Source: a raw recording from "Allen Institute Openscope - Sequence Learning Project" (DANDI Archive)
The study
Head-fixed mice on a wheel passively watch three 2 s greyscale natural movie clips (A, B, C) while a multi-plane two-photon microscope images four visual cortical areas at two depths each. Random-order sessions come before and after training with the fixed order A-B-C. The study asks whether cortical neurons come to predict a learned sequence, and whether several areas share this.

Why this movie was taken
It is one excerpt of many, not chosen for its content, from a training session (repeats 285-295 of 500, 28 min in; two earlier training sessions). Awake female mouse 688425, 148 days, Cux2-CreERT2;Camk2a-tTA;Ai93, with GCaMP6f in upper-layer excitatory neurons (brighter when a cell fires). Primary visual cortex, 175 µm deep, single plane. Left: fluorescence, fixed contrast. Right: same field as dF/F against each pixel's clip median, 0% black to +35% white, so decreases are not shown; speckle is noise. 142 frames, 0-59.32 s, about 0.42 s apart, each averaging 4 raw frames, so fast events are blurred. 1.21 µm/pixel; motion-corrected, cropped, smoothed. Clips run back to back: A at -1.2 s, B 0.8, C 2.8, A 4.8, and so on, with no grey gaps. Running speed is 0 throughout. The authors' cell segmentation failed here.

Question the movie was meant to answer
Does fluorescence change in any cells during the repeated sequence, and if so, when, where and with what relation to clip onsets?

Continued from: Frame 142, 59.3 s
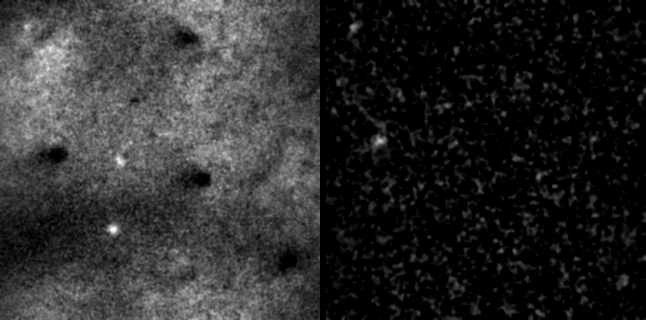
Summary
Upper-layer excitatory neurons combine thalamic and layer 4 visual signals with recurrent and feedback input. Their spikes admit calcium, which GCaMP6f reports with a delay. Here they fired sparsely and in turn, and most flashes lasted one to three samples. Different neurons took fixed places in the A-B-C cycle and many returned cycle after cycle, often with very different strength and sometimes not at all. A typical round is a cell at the C-to-A change (34.9 s), one late in A (30.3 s), one mid-B (31.6 s), one late in B (32.4 s) and a pair at the B-to-C change (8.8, 26.9 s). In other work, V1 responses to repeated natural movies are likewise brief episodes with stable timing and unstable gain [PMC8397750].

The lower of the two steadily visible cells differed. It fired repeatedly from 11.4 s onward in all three clips, with the longest events at 37.4-39.5, 42.9-45.4 and 46.7-49.2 s. Its early events lay below its median and so were hidden in dF/F. The diffuse neuropil signal averaged about 2% lower from mid-A to early B than from mid-B to early C, in all ten repeats.

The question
Yes. Fluorescence changes in scattered individual cells, and many changes are tied to clip phase. Of 60 active spots followed at fixed positions, 27 were phase-locked to the 6 s cycle (p < 0.01 against shuffled timing), compared with none or one when the recording was folded at wrong periods. The clearest are a cell 1.2-1.7 s into A in nine of ten repeats (0.0, 6.3, 12.2, 24.4, 30.3, 36.2, 42.5, 48.4, 54.3 s), a mid-B cell 0.6-1.0 s into B in nine of ten (for example 13.5, 19.8, 49.6 s), a late-B cell in eight of ten (2.5, 20.2, 50.5 s), a B-to-C cell in eight of ten (8.8, 14.7, 26.9 s) and a C-to-A cell in seven of ten (16.8, 34.9, 58.9 s).

Most of this is probably clip drive, not prediction. In a recording of the same field six days earlier, before training and with clips in random order, the place of the late-A cell lit late in 7 of 12 As, its neighbour's in 10 of 12, the mid-B cell's in 6 of 7 Bs and an early-C cell's in 6 of 7 Cs, after various preceding stimuli and rarely during others. The mouse was running then, so strengths cannot be compared. The cells at clip changes are less certain: late drive from the outgoing clip, anticipation and fast onset responses overlap at this frame rate. A learned component would need omitted or reordered clips after training.

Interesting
1. The lower steady cell looks filled and holds calcium for seconds while most others clear within a few frames, and it alone among the bright cells ignores the clips. It may fire in prolonged bursts, or carry excess indicator that buffers calcium or signals poor health. The slow events are clear, the cause uncertain. Raw-rate traces across sessions, nuclear-filling measurements and targeted electrophysiology would help.

2. The diffuse glow dips repeatedly without locomotion, mostly from A into early B (11.8, 29.4, 35.8, 42.5 s) but once deeply in C (52.6 s). The recurrence suggests weaker shared drive from that part of the sequence, and I am moderately confident of a neural cause: the upper steady cell did not dim with it and vessels showed no matching change. Slow arousal changes and small depth shifts are not excluded. Pupil tracking and a calcium-independent red marker would test this.

3. The same neurons fail on some repeats. The C-to-A cell fired in five successive cycles from 10.9 to 34.9 s, skipped three (40.8, 46.9, 52.9 s) and returned at 58.9 s. Eye movements, arousal or variable recurrent gain could each do this; eye tracking with many more repeats would separate them. Thin processes that light briefly, as at 9.7 s, may be dendrites carrying back-propagating spikes or local calcium events.

